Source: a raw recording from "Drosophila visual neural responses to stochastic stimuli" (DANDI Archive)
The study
The authors alter ion channel expression in single cell types of the fly's motion-detection circuit, image neurons by two-photon microscopy while flies view visual stimuli, and ask how the timing of inputs sets the speed tuning of motion detection.

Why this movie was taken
It is one of many recordings in the collection, from a female that is, going by its label (T4T5_GC6f_Mi1), a genetic control: Mi1 driver, no manipulation. Direction-selective T4 (light edges) and T5 (dark edges) neurons in the optic lobe carry GCaMP6f, brighter when calcium rises. Left: fluorescence, fixed contrast. Right: dF/F against each pixel's 25th percentile in this clip, from -45.1% (black) to +505.7% (white), dim pixels damped. Excitation 930 nm. The clip covers 0 to 59.69 s, raw frames 1-780 of 11199, four averaged per frame (about 0.31 s apart, assuming 13 Hz; the series header says 3 Hz). Stimulus content and times are not stored; scale is not recorded. Frames appear already motion-corrected, so black margins and jumps can occur; 10 shifted raw frames were moved back. Stripes or uniform flicker are probably stray stimulus light. Orientation may be rotated or mirrored.

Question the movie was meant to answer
In this control fly, does calcium in the labelled neurons change during the session, and if so where and when?

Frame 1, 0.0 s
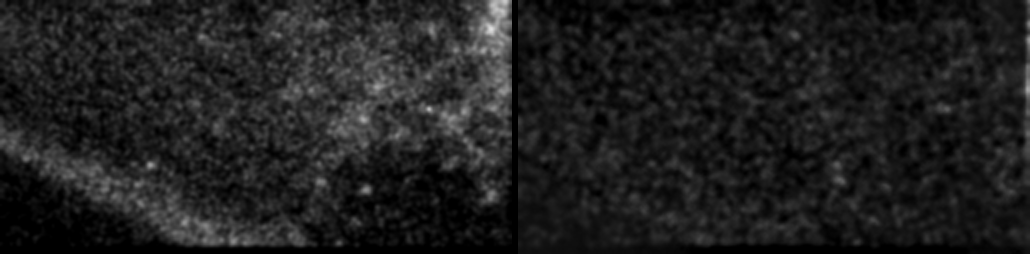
T4 and T5 are the fly's first direction-selective motion neurons. From other work, T4 dendrites in the innermost medulla layer compare inputs from neighbouring columns after light increments, including fast excitation from Mi1, while T5 dendrites in the outer lobula do the same for light decrements. Both send axons to the lobula plate, where four layers each receive one preferred direction. Their tuning to speed depends on how the input signals differ in timing, which is why the study alters channels in single input types. This fly carries the Mi1 driver without a manipulation, so it should show the circuit's normal behaviour.

GCaMP6f reports calcium in the T4/T5 processes, where a preferred moving edge would depolarise the cells and open voltage-gated calcium channels. The labelled neurites form a diffuse neuropil with a denser strip along one margin and brighter, patchy tissue on the opposite side. These are probably lobula plate terminals with adjoining dendritic or fibre layers, but one plane cannot settle that.

The neurons now sit near their resting calcium level: dF/F is low and finely speckled, as photon noise would be, with no terminal or layer clearly active. The resting fluorescence shows where indicator lies, not which cells are firing.

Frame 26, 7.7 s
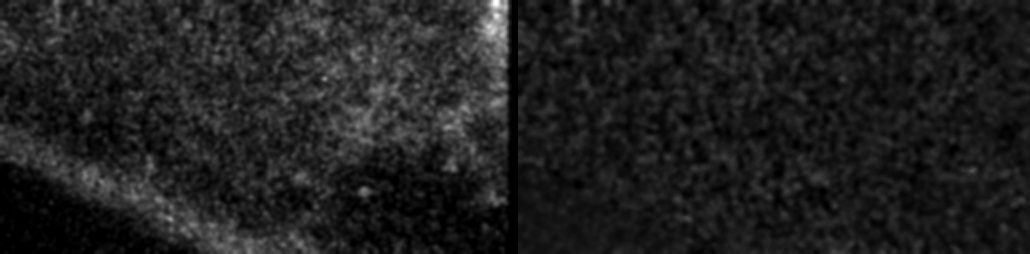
The T4 and T5 neurites stay near resting calcium through these first eight seconds. No layer or group of terminals brightens together and holds it, and dF/F is mostly fine speckle. Labelled neuropil brightens weakly and diffusely, by roughly 15 to 20%, at 0.6 to 0.9 s and is back by about 2 s, while unlabelled regions do not follow. That could be a weak response as recording and stimulation start, or a small focus change. A few points beside the unlabelled gap flare for one time point near 3.7 s; they are small bright puncta against dark tissue, so noise or a slight displacement explains them better than calcium entry.

This quiet is what direction-selective cells should show without a preferred moving edge. In other work, T4 and T5 barely respond to a static or uniform scene. Light in the tissue-free regions, probably stray from the stimulus screen, is also steady to 7.7 s, so probably no edge is moving yet, although weak responses buried in photon noise remain possible.

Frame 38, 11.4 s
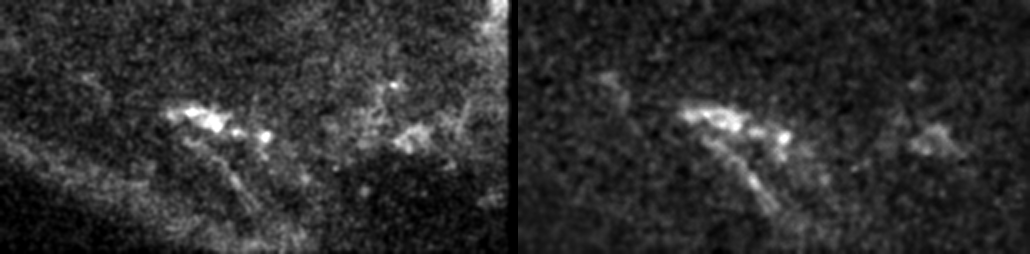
A subset of T4/T5 neurites has now taken up calcium, the first clear response of the clip. The cells stay at rest through 10.2 s. A faint patch then rises near the unlabelled gap by 10.8 s, and by 11.4 s a beaded band farther from the gap is several-fold above baseline, with a thin process running from near it toward the dense strip. A weaker cluster lights on the gap's other border, while most neuropil stays quiet.

The beads are probably presynaptic swellings, and the thin process an axon or a bundle of axons, filling as depolarisation opens voltage-gated calcium channels. Light in the tissue-free regions has been climbing since about 9 s. It is probably stray stimulus light, so a bright edge may be sweeping the screen, the kind of motion that drives T4. The shift of the active site away from the gap may follow that edge across the retinotopic map, but two time points cannot prove it. The puncta in the gap hold their place, arguing against sideways displacement, though the slightly dimmer, broader strip leaves a small focus change possible.

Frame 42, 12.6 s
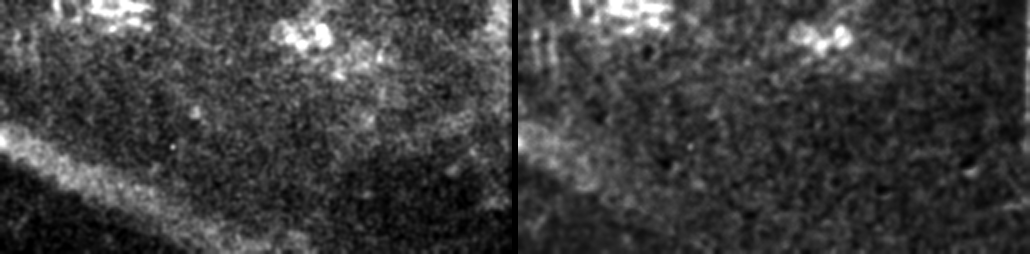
Calcium now passes from one group of T4/T5 neurites to the next, strengthening the case for an edge crossing their retinotopic map. The first beaded band peaks at 11.7 s; by 12.0 s new beads light beyond it, farther from the gap, served by a second thin process. The original band fades over 12.3 to 12.6 s as activity reaches the edge of the imaged tissue. A second cluster, nearer the gap, follows at 12.3 s and shifts the same way, perhaps in another layer.

The dense strip joins in, its raised dF/F starting at the gap end and retreating to the far end by 12.6 s. Since the active processes run toward it, the strip probably holds these cells' dendrites or axons. Each site's quick fall fits brief drive plus calcium extrusion and GCaMP6f unbinding. Frame jumps at 12.3 and 12.6 s blur exact positions, but the strip keeps its line, so wholesale displacement cannot explain the sequence.

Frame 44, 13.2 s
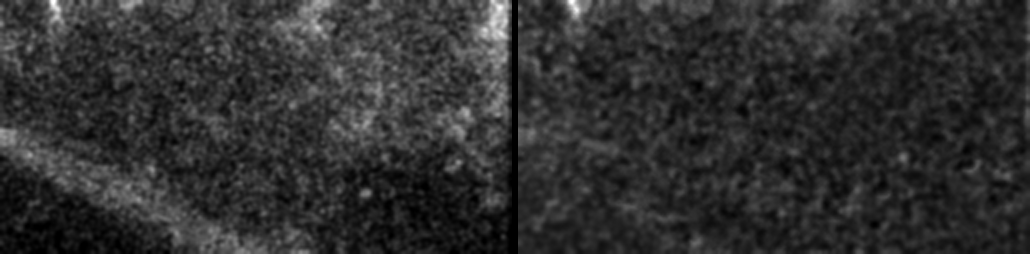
The T4/T5 neurites are returning to rest, so the wave of drive has probably left the columns in this plane. The outer beaded group falls first, losing almost half of its signal between 12.6 and 12.9 s, while the second cluster has lost little, its remaining calcium closer to the tissue margin. Both are close to baseline by 13.2 s, apart from some residue at the margin. The dense strip's far end has lost most of its excess, but is still above the rest of the strip. Resting neuropil stays visible and the puncta in the gap hold their place, so loss of focus or sideways slippage is unlikely to explain this.

Such a prompt fall suggests the depolarisation ended rather than adapted slowly, with the voltage-gated channels closing and pumps clearing the calcium; GCaMP6f's own decay limits how fast we can see it. A single thin process at the margin stays bright throughout, perhaps belonging to cells still driven just outside the field, or clearing calcium more slowly.

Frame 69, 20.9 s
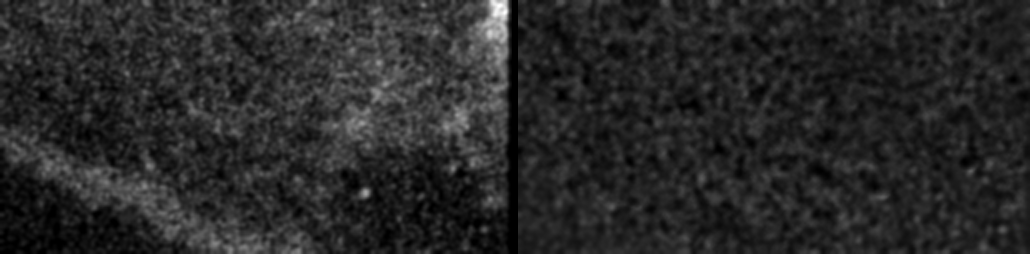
The T4 and T5 neurites finish returning to rest and then stay there, so the earlier wave was a discrete episode of drive, not the start of sustained activity. The thin process at the margin, the last one still lit, has lost its excess calcium by 14.5 s and can no longer be told from the surrounding neuropil. It therefore outlasted its neighbours by little more than a second, which fits a slightly later end of drive or slower clearance. The strip's remaining excess is gone by then too.

From 15.7 to 20.9 s no terminal group, layer or strip rises above speckle. dF/F nevertheless sits some 20 to 30% above its earlier level throughout. That is not calcium: the tissue-free regions have gained the same absolute brightness as the neuropil, as stray light from a brighter stimulus screen would add. The light rose across the wave and then held, so a bright edge probably crossed the screen and left it bright. T4 and T5 then stay silent because steady brightness contains no motion, as expected of cells that detect moving edges rather than light level.

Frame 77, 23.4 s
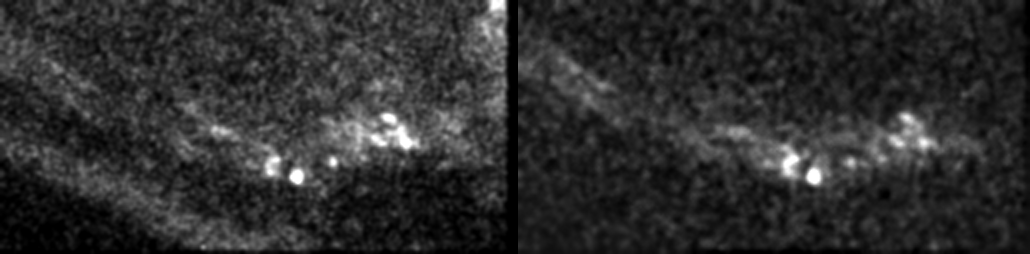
A second wave of T4/T5 activity begins at the gap's border, so the quiet reflected missing effective drive, not unresponsive cells. The neurites rest through 22.5 s. At 22.8 s two beads on the border light, one where the first wave's earliest beads lay, and by 23.1 s they are several-fold above baseline. Weaker patches then appear toward the brighter neuropil and a small focus far along the opposite side. By 23.4 s the patch has become a bright bead cluster, and a fainter band of fibres extends toward that far focus.

Activity therefore starts at one place and recruits neurites along both sides within about half a second, which fits a long edge reaching these columns slightly obliquely. The dense strip, active in the earlier wave, shows no rise. Light in the tissue-free regions is now falling, whereas it climbed during the first wave. A dark edge, which drives T5 and not T4, is therefore the likeliest stimulus, and the strip may hold T4 dendrites. The strip looks dimmer and broader at 23.4 s, suggesting a small focus shift, but that cannot readily explain new beads this bright.

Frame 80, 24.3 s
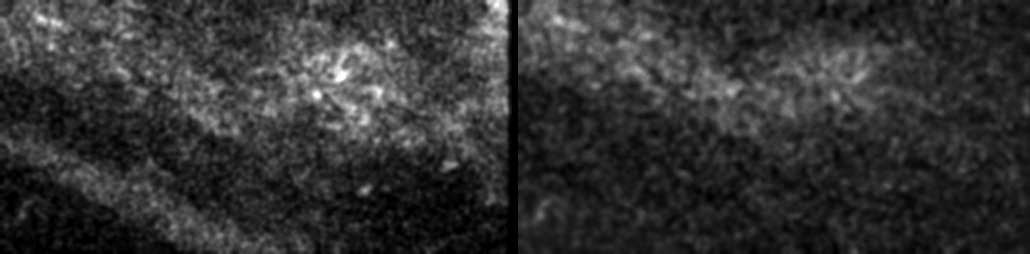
The active T4/T5 neurites hand calcium on from the gap's border into deeper neuropil, each group emptying as the next fills. The border beads, strongest at 23.4 s, have halved by 23.7 s, as a pair of beads further along the same arm brightens and the cluster opposite spreads. By 24.0 s that cluster's activity lies further inward, while fibres toward the far side reach their own peak. By 24.3 s the bright beads are gone, but a broad band of weaker activity has moved deeper on both sides and covers about as much neuropil as before.

Both arms shift inward together, so a long edge crossing successive columns explains this well; successive recruitment of neighbouring layers is also possible. The diffuse band is probably the advancing front in many fine neurites, mixed with calcium that earlier sites have yet to clear. The dense strip shows no clear rise. The gap puncta hold their place from 23.7 s, arguing against sideways slippage, but a focus change may add to the blurring.

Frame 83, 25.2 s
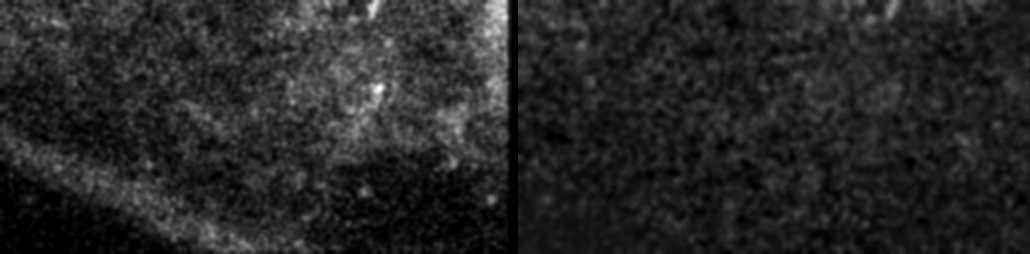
The second T4/T5 wave travels on through deeper neuropil to the tissue margin. By 24.6 s calcium has concentrated in a narrow band of fibres ending in a bright bead, farther from the gap, while beads on the opposite arm light at the margin and the tissue behind falls quiet. By 24.9 s the band has dimmed and new beads glow at the margin beyond it; by 25.2 s only one thin process there stays strongly raised.

This ordered handover strengthens the case for a long edge driving successive columns, each briefly, then leaving the imaged part of the map. The gap puncta hold their place, arguing against slippage. One bead the wave has already passed still holds nearly twice its resting fluorescence at 25.2 s, perhaps a terminal that clears calcium slowly. The dense strip again shows no rise, while light in the tissue-free regions falls most of the way back to its starting level. Both fit a dark edge driving T5 cells whose dendrites lie elsewhere, in the lobula.

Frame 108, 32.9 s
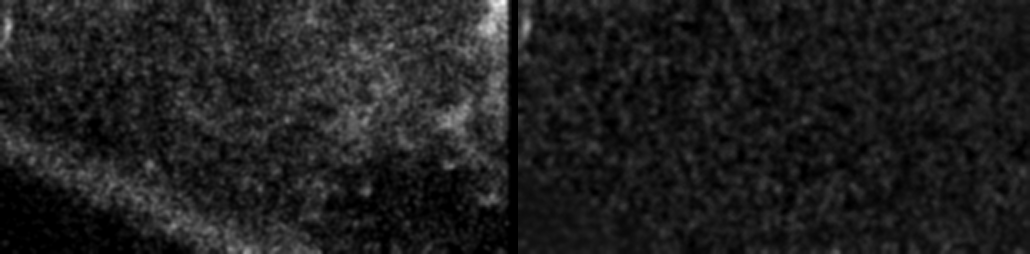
The T4 and T5 neurites finish clearing calcium and rest for several seconds, so the second wave, like the first, was a discrete episode of drive. The last active process at the margin and the slow neuropil bead have both lost their excess by 26.5 s, and no terminal group or layer rises above speckle through 31.7 s. Light in the tissue-free regions is back at its opening level and steady, so the screen is probably dark and still. The gap puncta and dense strip remain in place, so the silence probably reflects absent motion in these columns.

At 32.9 s one short process lights at the tissue margin farthest from the gap, with a faint thin streak between it and the brighter neuropil. These may be axons filling as a new stimulus reaches the edge of the imaged map. A single time point at the field edge cannot exclude tissue shifting into view.

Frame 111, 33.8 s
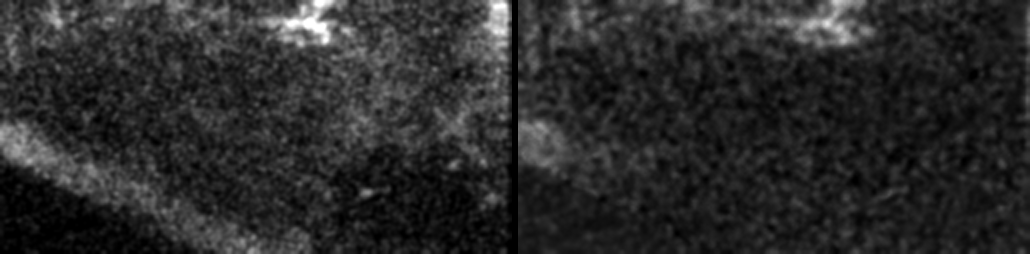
A third T4/T5 wave has begun, and it appears to enter from the side where the first two left. The marginal process seen at 32.9 s stays bright at 33.2 s as a small loop and weakens by 33.5 s, so it was more than a one-frame flicker; the faint streak beside it does not persist. By 33.8 s a beaded cluster at the margin opposite the gap is several-fold above baseline, with fainter fibres trailing along that margin, and the dense strip's far end has risen too.

In the first wave the strip lit at its gap end first, so a far-end start suggests motion in the opposite direction across the map, though later frames must show the spread. Light in the tissue-free regions has begun to climb again, as in the first wave, after falling during the second, when the strip was silent. The strip therefore goes with probable bright edges. In other work T4 prefers bright edges and has its dendrites in medulla layer 10 (PMC7069908), so the strip is probably that layer, with T5 carrying the second wave. The main gap puncta hold their place, arguing against slippage.

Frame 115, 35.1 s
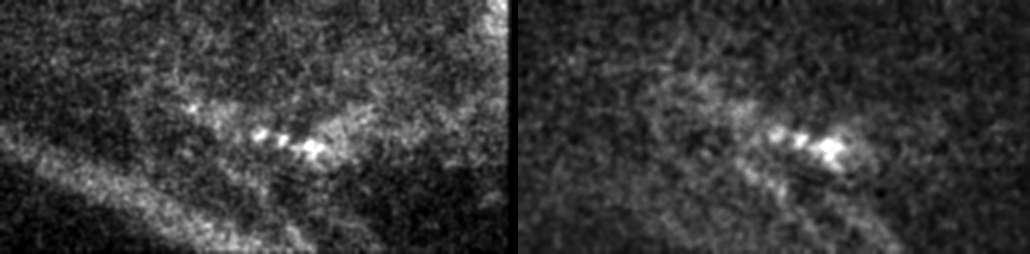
The third T4/T5 wave crosses most of the imaged map in about 1.3 s, travelling toward the gap, opposite to the first two. Calcium fills beads along the far margin at 34.2 s, breaks into many small foci in mid-neuropil at 34.5 s, and by 34.8 s occupies a string of beads by the gap's border. By 35.1 s the brightest bead lies nearest the gap, and the margin is quiet. The dense strip follows the same order: its far end rises first, then stretches nearer the gap. By 35.1 s it has lost most of its excess, but its gap end, last to fill, is still raised.

At 34.8 s two thin processes carry calcium between the beads and the strip, probably axons joining terminals to dendrites. A strip that responds to both directions fits dendrites, where in other work all four directional subtypes intermingle, while their terminals separate into layers. The frames at 34.2 and 34.5 s are cropped by a large motion correction, but strip and gap puncta stay aligned, so displacement cannot explain the sweep.

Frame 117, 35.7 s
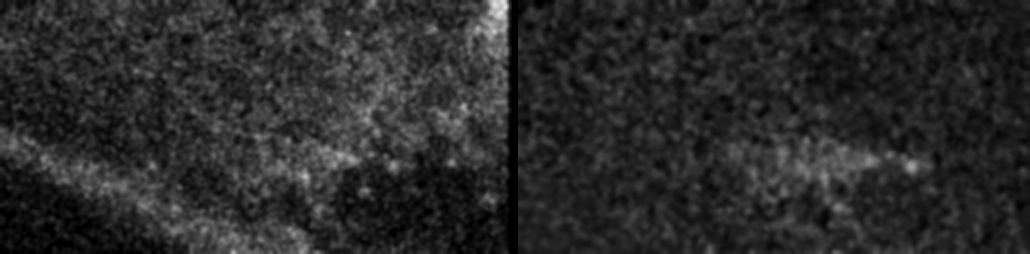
The third T4/T5 wave makes a last step along the gap's border and then collapses, so drive is probably leaving the imaged columns. By 35.4 s the two trailing beads have emptied and the leading cluster has dimmed, while a separate bead lights further along the border, toward the brighter neuropil. By 35.7 s only that bead and a weak haze remain clear, probably residual calcium in fine neurites and the indicator's slow tail.

The thin processes running toward the dense strip are still well above background at 35.4 s, when the strip has nearly returned to it, then fall by half or more by 35.7 s. This lag fits axons still clearing calcium after their dendrites have lost drive, but the processes may also serve a stretch of strip that lies outside the field and was driven last.

Puncta inside the gap become clearer at 35.4 s, so a small focus change may exaggerate the new bead. It cannot readily explain the border cluster's fall, because those puncta and the strip remain visible at 35.7 s.

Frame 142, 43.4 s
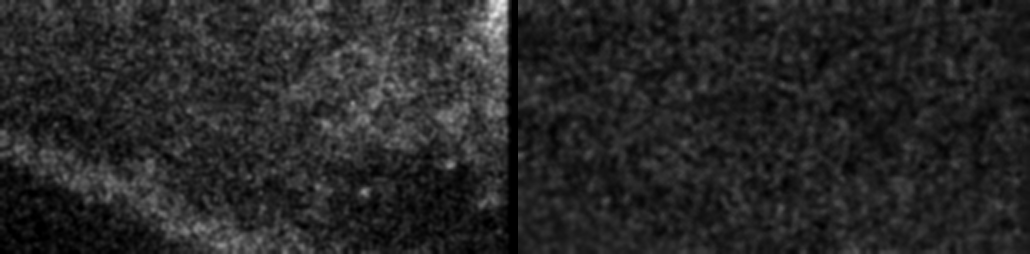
The T4 and T5 neurites clear the last calcium of the third wave and return to rest. The border bead and the haze behind it are gone by 36.9 s, little more than a second later, which supports reading the haze as residual calcium and indicator decay rather than continued drive. From then to 43.4 s no terminal group, process or part of the dense strip rises above speckle. The gap puncta, strip and resting neuropil remain visible, so lost focus is unlikely to explain the silence.

Three waves of roughly two to three seconds, starting about 10 to 12 s apart and each followed by silence, suggest separate stimulus presentations with pauses. The light in the tissue-free regions supports this: it rose across the first wave, fell across the second, rose across the third, and now holds high, lifting dF/F everywhere by about a quarter without calcium entry. Probably bright, dark and bright edges crossed the screen in turn. The cells show no lingering activity at either light level, as expected if they answer motion rather than brightness and their voltage-gated calcium channels stay mostly closed until it arrives.

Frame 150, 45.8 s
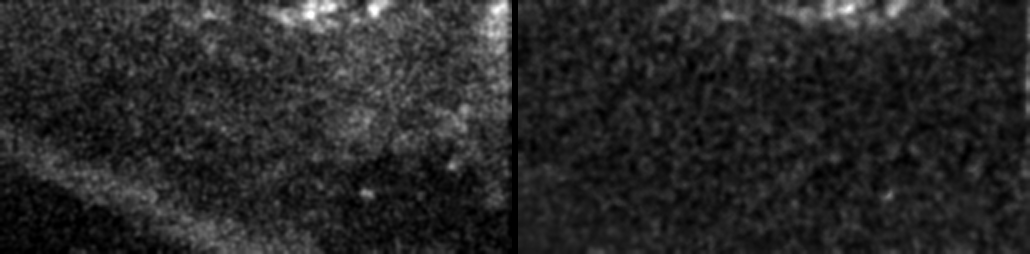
A fourth group of T4/T5 neurites has begun to take up calcium at the tissue margin opposite the gap, about 13 s after the third wave began. The cells rest through 45.5 s. One time point later, a row of beads along that margin is several-fold above baseline, with weaker foci continuing along it, while the deeper neuropil stays quiet. The beads are probably presynaptic swellings filling through voltage-gated calcium channels. Their near-simultaneous start along the margin fits a long edge reaching a line of neighbouring columns, probably from the side where the third wave entered, though its direction is not yet visible.

The dense strip shows no clear rise, whereas its far end joined early in the third wave. If it stays silent, this response would resemble the second, weakly supporting two cell groups, perhaps T4 and T5. A gap punctum looks slightly brighter, so a small focus or position shift is possible, but the strip and puncta barely move, making newly exposed tissue an unlikely explanation.

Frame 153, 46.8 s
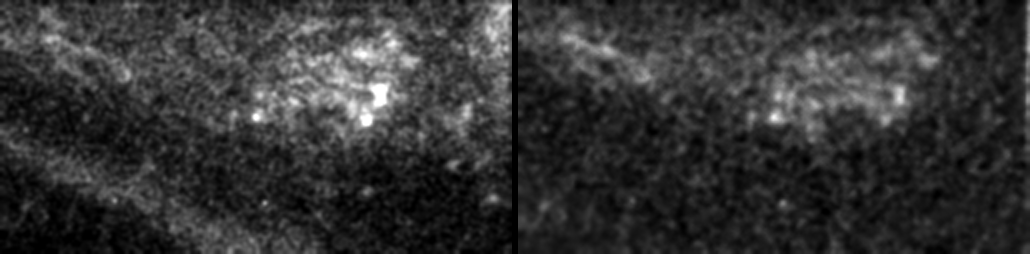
The fourth T4/T5 wave is travelling from the far margin toward the gap, in the third wave's direction. By 46.2 s calcium fills an interconnected row of beads and fibres just inside the margin. The brightest beads stay lit at 46.5 s as activity thickens deeper and a short process lights ahead of them. By 46.8 s most of that band has emptied, and a weaker, broader cluster sits nearer the gap.

A second arm lights around 46.5 s beyond the quieter middle and by 46.8 s forms a narrow band roughly parallel to the dense strip, perhaps terminals of another lobula plate layer or another part of the map. The strip and gap puncta hold their place, so displacement cannot explain the advance.

The strip still shows no clear rise, and light in the tissue-free regions is falling, as in the second wave. The second and fourth waves thus run in opposite directions with falling light and a silent strip, as the first and third did with rising light and an active one. That pairing fits dark and bright edges, each shown in two directions, with T5 answering the dark ones and T4, whose dendrites the strip probably holds, the bright ones. The light is an indirect cue, since the stimulus itself is not recorded.

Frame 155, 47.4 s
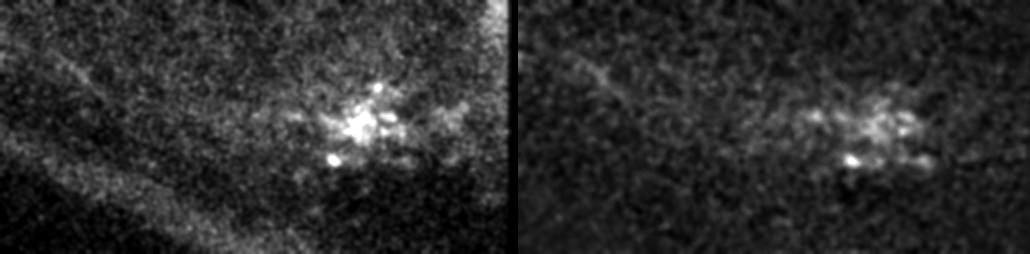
The fourth T4/T5 wave has reached the gap's border and is starting to run down, so the edge has probably crossed most of the columns in this plane. By 47.1 s calcium has drawn out of the broad cluster into a compact, very bright group of beads, with a fibre running back toward the middle of the neuropil. By 47.4 s that group has weakened and split into separate foci, while a new bead and fainter companions light at the border itself. This fits successive terminals filling briefly, each emptying as the next is driven.

The second arm loses its calcium without an equally bright successor: it is dimmer and patchier at 47.1 s, and only a thin process, probably an axon, remains at 47.4 s. Drive may be ending sooner in that part of the map.

The strip again shows no clear rise, though it looks broader, and the gap puncta fade at 47.4 s. A small focus change may therefore add to the new bead, but not readily to the whole ordered advance.

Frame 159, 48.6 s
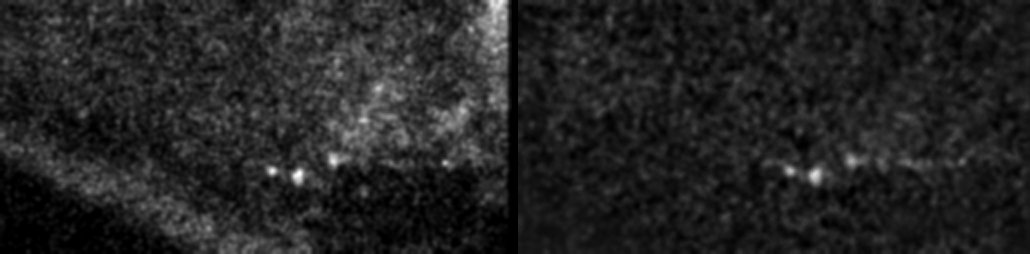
The fourth T4/T5 wave has narrowed to the gap's border, where a few terminals hold calcium after the rest have mostly cleared. By 47.7 s the compact bead group has fallen to a fading haze and the second arm's thin process is near baseline, while two new beads light further along the border, toward the dense strip. These are the same two beads that opened the second wave, now driven last, so the two waves probably swept one retinotopic map in opposite directions.

The new beads do not empty at once: the brighter one is still more than threefold above baseline at 48.6 s. In the second wave the same bead lost about half of its signal in a single 0.3 s step, so inherently slow clearance is an unlikely reason. Continued drive as the edge ends its sweep at this part of the map, or overlapping inputs from a different directional subtype, fits better. Faint fibres along the border also stay raised, but their flicker, like the older border bead's dip at 48.3 s, is probably small focus change.

The strip still shows no clear rise, so the fourth wave keeps resembling the second.

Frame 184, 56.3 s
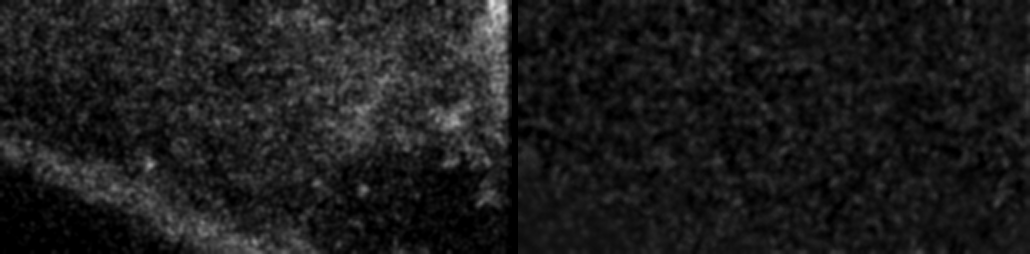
The T4 and T5 neurites clear the last calcium of the fourth wave and return to rest. The beads on the gap's border, still clearly raised at 48.6 s, are close to baseline by 49.8 s, and the faint fibres beside them fade over the same interval. By 51.1 s hardly any residue can be told from speckle. Since these beads emptied faster in the second wave, their persistence probably reflects a later or slower end of drive, not a fixed limit on clearance.

No terminal group, process or part of the dense strip then rises through 56.3 s. A small spot beside the strip at 56.3 s has little dF/F, so I would not call it a response. The gap punctum dims and returns, suggesting small focus changes, but the strip and neuropil stay visible, so lost focus is unlikely to explain the silence.

The fourth wave lasted about three seconds or slightly more. Light in the tissue-free regions has returned to its low level and stays there, so this pause probably follows a dark edge that left the screen dark. If the earlier spacing of 10 to 13 s holds, another response would be due about now.

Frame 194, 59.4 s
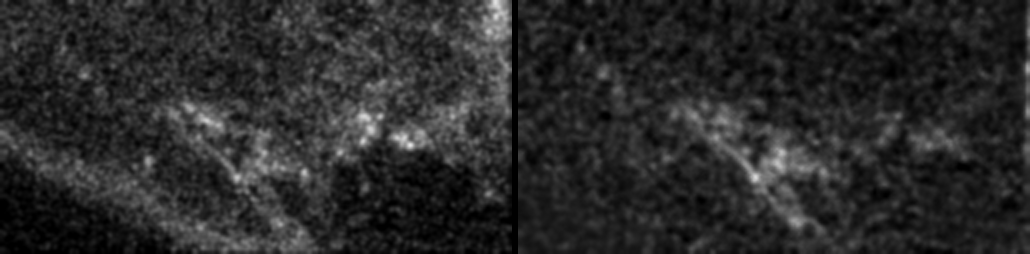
A fifth T4/T5 wave has begun, about 13 s after the fourth, which again fits separate stimulus presentations. The cells rest through 58.8 s. At 59.1 s beads light at the gap's border, at or close to the sites where the first and second waves started. By 59.4 s the border bead has lost more than half of its signal, while beads in mid-neuropil and along the border toward the brighter neuropil are clearly raised. A thin, beaded process, probably an axon or axon bundle, now runs from the mid-neuropil group toward the gap end of the dense strip.

The early shift from border to mid-neuropil suggests motion away from the gap, as in the first two waves. Light in the tissue-free regions has been climbing since about 57.5 s, as it did before the first and third waves, so a bright edge driving T4 is the likeliest cause. The strip itself shows no clear rise yet; in the first wave it also lagged the earliest beads, by nearly a second.

The strip looks dimmer and the gap punctum fades, so a focus change may have exposed some fibres. It cannot readily account for so many separate sites brightening.

